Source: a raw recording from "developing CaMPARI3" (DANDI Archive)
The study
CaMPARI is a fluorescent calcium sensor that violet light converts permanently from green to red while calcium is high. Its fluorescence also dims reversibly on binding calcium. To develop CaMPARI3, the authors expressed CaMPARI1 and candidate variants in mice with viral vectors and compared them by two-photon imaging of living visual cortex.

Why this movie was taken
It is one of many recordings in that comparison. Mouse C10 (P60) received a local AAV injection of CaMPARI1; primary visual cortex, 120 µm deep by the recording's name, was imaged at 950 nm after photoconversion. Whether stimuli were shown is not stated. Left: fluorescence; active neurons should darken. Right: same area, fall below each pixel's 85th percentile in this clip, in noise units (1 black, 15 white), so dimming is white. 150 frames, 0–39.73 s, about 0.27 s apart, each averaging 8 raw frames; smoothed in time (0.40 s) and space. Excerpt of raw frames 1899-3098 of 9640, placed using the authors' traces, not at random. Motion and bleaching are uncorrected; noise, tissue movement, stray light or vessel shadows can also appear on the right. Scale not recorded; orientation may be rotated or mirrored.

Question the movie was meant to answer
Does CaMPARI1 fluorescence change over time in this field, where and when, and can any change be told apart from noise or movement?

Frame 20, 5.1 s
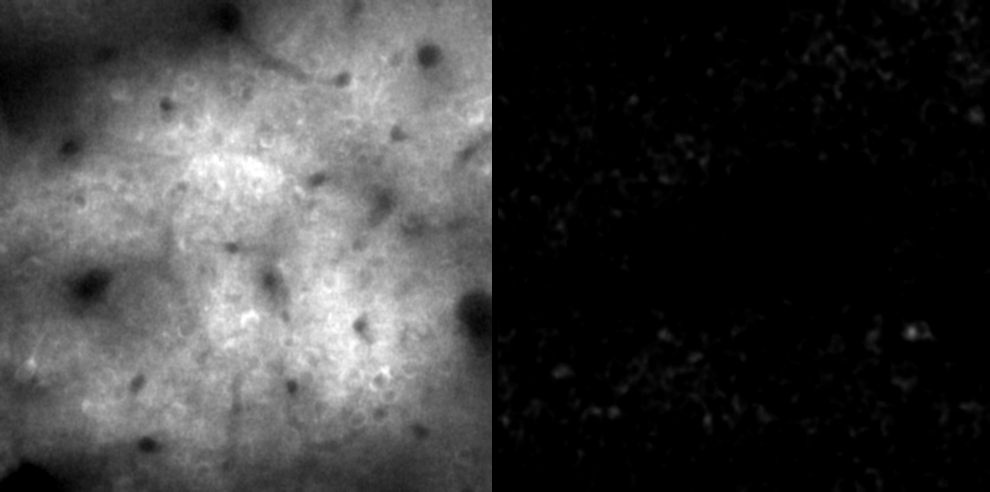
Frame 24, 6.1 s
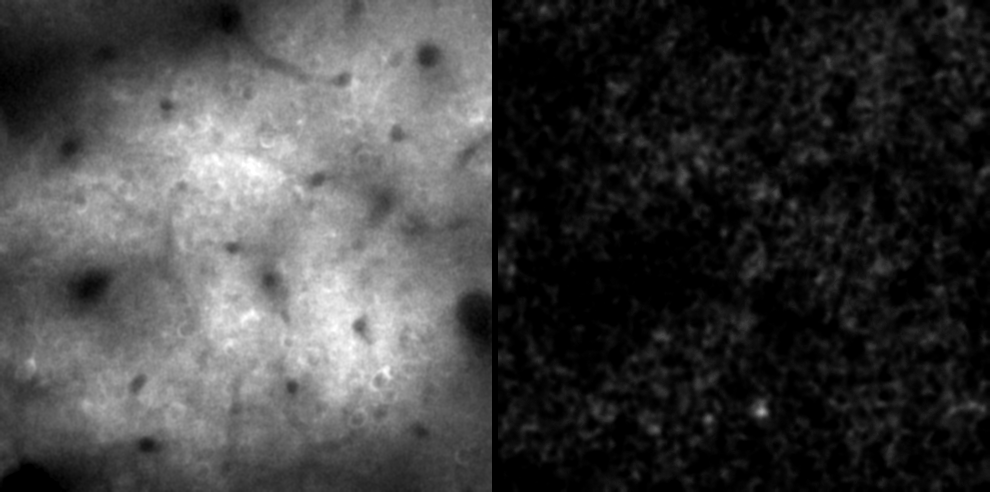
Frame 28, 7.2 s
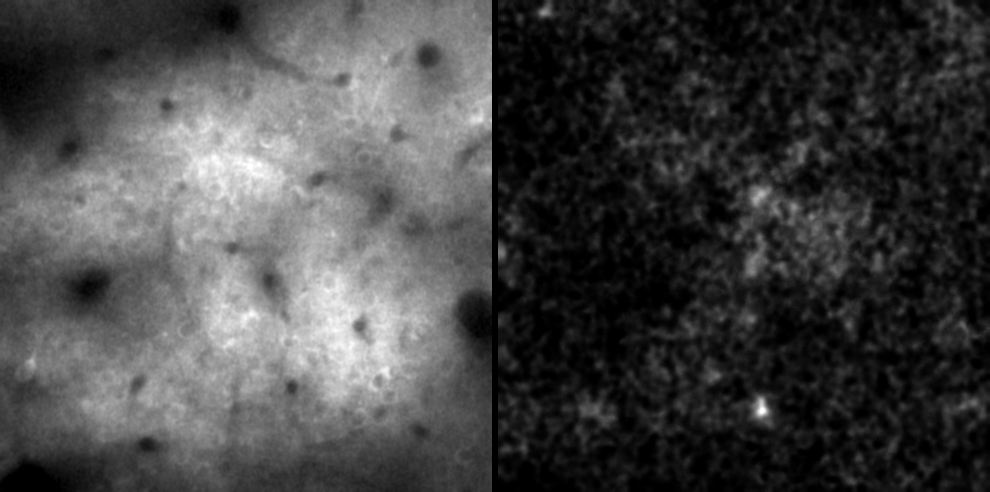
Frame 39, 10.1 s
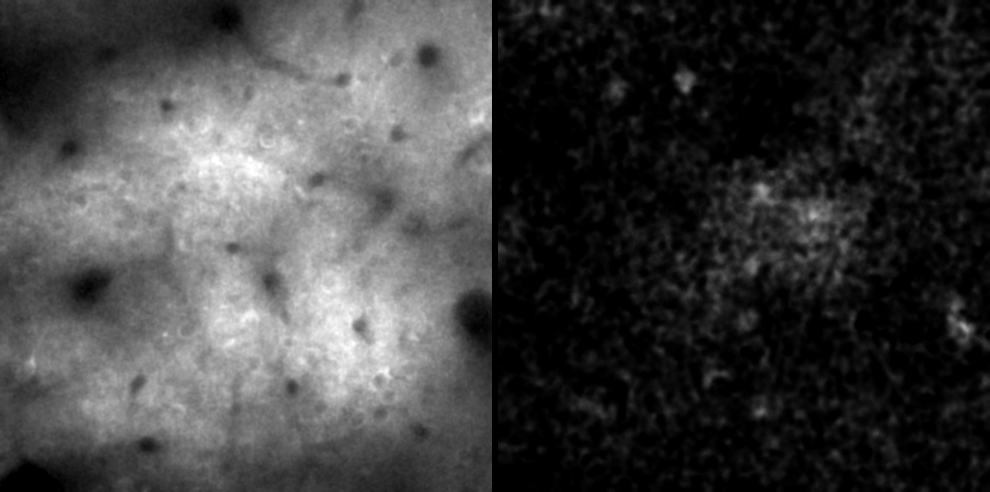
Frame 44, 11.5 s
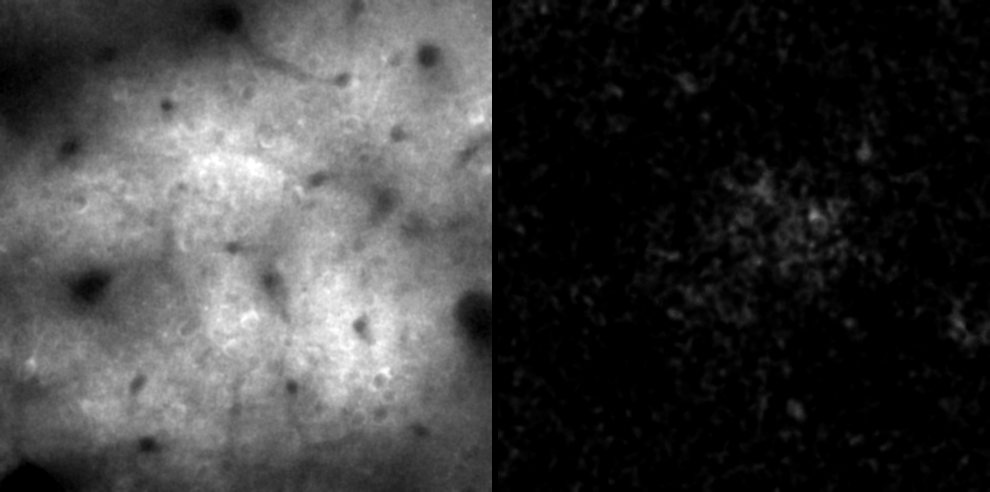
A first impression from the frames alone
One source dims late in every cycle, around or before the broad episode begins. Seen, combining the contact sheets with the notes: this source dims near 4.3 s, 14-15.5 s, 27.5 s and weakly near 38.1 s. The broad episodes begin near 4.5, 16.5 and 28.6 s, so each event falls close to, or one to two seconds before, an onset, and the last falls where a fourth onset would be approaching. The notes link only 4, 15 and 27.5 s and treat them as separate reactivations. The dimming curls around a dark centre at 5.1 and 15.7 s, which suits cytoplasm around a nucleus. Inference: if the 12 s schedule is a stimulus cycle, this cell may respond in the gap between stimuli (an OFF or grey-screen response), be released from suppression, or anticipate the next stimulus. Blood absorption peaking with the neuropil would give the opposite phase, so this helps separate calcium from the shared signal.

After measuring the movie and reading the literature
A visual-cortex neuron active between periodic field-wide dimmings
In mouse visual cortex one cell body dimmed (a sign of calcium rise) four times in 40 seconds, each time shortly before a repeating field-wide dimming began or was due, but four events from one cell are too few to tell a timed response from spontaneous firing that happened to fall in the gaps.

What cannot be settled comes first. The note's claim of a link to a repeating schedule needs the full recording and a stimulus log. Neither is available, and the one test against free-running activity did not favour locking (p 0.40).

What is seen is narrow and solid. CaMPARI1 darkens when calcium rises. One cell body, in one movie, dims at 4.3, 15.2, 27.5 and 38.1 s by 5-10 % relative to its surround and 5-11 % in raw fluorescence. With the mask fixed from the first event, 0 of 3,669 comparison sites matched the other three together. Tissue shift predicts under 0.1 % change and correction leaves the trace unchanged; the vessel moves in the opposite direction. The second event is weak and diffuse.

Raw-data handling was checked as far as possible. Averaging eight frames and 0.4 s smoothing can blur onsets but not create 2-3 s dips. The percentile display is not the source, because the dips are in the left panel. The excerpt was chosen to include a clear dip, and the source was picked from 60 detections, so four of four events in the gap is flattered by selection.

The field dims with a 12-s period. All falls sit at 8.2-9.4 s of the 12-s recording clock in 4 of 6 movies; in the other two only 1 of 4 and 1 of 5 do. This suggests an external schedule, and an earlier protocol of 4 s grating plus 8 s grey fits. That is inference. On it, our cell starts 4.6-6.5 s after stimulus end: slow and loose for an OFF response. Uniform phases give p 0.018, uncorrected. Troughs fit an 11.4-s interval, so they tend to lead more each cycle.

A second soma 365 px away shares 3 of the 4 events; its dip near 16 s is within background. The correlation is 0.74, or 0.64 without field and drift, but a search of the whole field with shifted traces reaches 0.781 against 0.783. Sharing is suggestive, and a wide ensemble is not shown: 61 positive against 58 negative partners.

No repeat was found: 2 of 113 multi-event somata in five other movies had all events in the late gap, both in one movie where 2.2 were expected. Two of those movies were weak tests.

Gap-tuned neurons are already described (PMC11015011). What is left is one real neuron-like signal, possibly a gap-active cell, most simply spontaneous or network activity. Cause, cell type and phase locking are untested.

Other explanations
1. Response timed to the gap (slow OFF or grey-screen): about 0.2. For: 4 of 4 events in the late gap; p 0.018 against uniform phases, not corrected for picking 1 cell among 60 detected sources. Main-movie somata with 3 or more late-gap events: 3 seen, 0.9 expected, p 0.04, but the window was set from this cell and the cell is counted. Against: half-onsets 4.6-6.5 s after inferred stimulus end, loose; no repeat elsewhere.
2. Anticipation: about 0.04. For: each event precedes a fall. Against: loose timing, early drift; the earlier study used lightly anaesthetised mice (state here unknown).
3. Shared state or behavioural event: untested, inside the favoured class.
4. Motion: under 0.02.
5. Blood absorption: about 0.02; soma-shaped and opposite to the field trace.
6. Surround subtraction or percentile display: under 0.03 for this cell, as raw left-panel fluorescence falls 5-11 %. It can make weak late-gap sites elsewhere.

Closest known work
Nearest: PMC11015011 (opened by passage): awake mouse visual cortex; a class of neurons tuned to interstimulus periods, some inactivated by gratings. Same: activity in gaps. Differs: large populations, many trials, known stimuli. Left as new: only one example of possible gap activity seen with a dimming sensor; no new principle.
PMC9871923 (opened by passage): CaMPARI1 in V1 at 950 nm, 30 Hz, 4 s gratings plus 4 or 8 s grey. Same method; counts cells dimming during stimuli. Its Fig 4A caption describes traces of tuned and oriented cells; gap-active cells not reported in passages read.
PMC10849505 (opened by passage): ramping late in an 0.8 s grey gap, present before training. Differs: much shorter gap, awake mice, trained sequences.
PMC10213453 (opened by passage): gratings with 12 s blanks, protocol comparison only.
PMC6202339 (abstract only): CaMPARI2.

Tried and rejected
Motion registration, vessel traces and comparison masks rejected displacement, a vessel copy and noise. Wide ensemble: not supported; 61 positive and 58 negative partner sites. Three further somata were checked against the four times: x 59, y 229 has 3 of 4 but also a long separate transient and r 0.38; x 61, y 375 has clearly only the first; x 286, y 287 has events at 4.5 and 27.2 s, with nothing near 15 s. General late-gap preference: in the same-mouse movie somatic drops cluster at 8-10 s on the clock, and in the main movie they are spread over the cycle. At the strict threshold only 5 drops remained in the main movie, too few to use. First script failed on an import.
Corrected from the first draft: field cycle now 4 of 6 movies, not at least 5; second soma now 3 of 4 events; whole-field search correction added to its correlation.

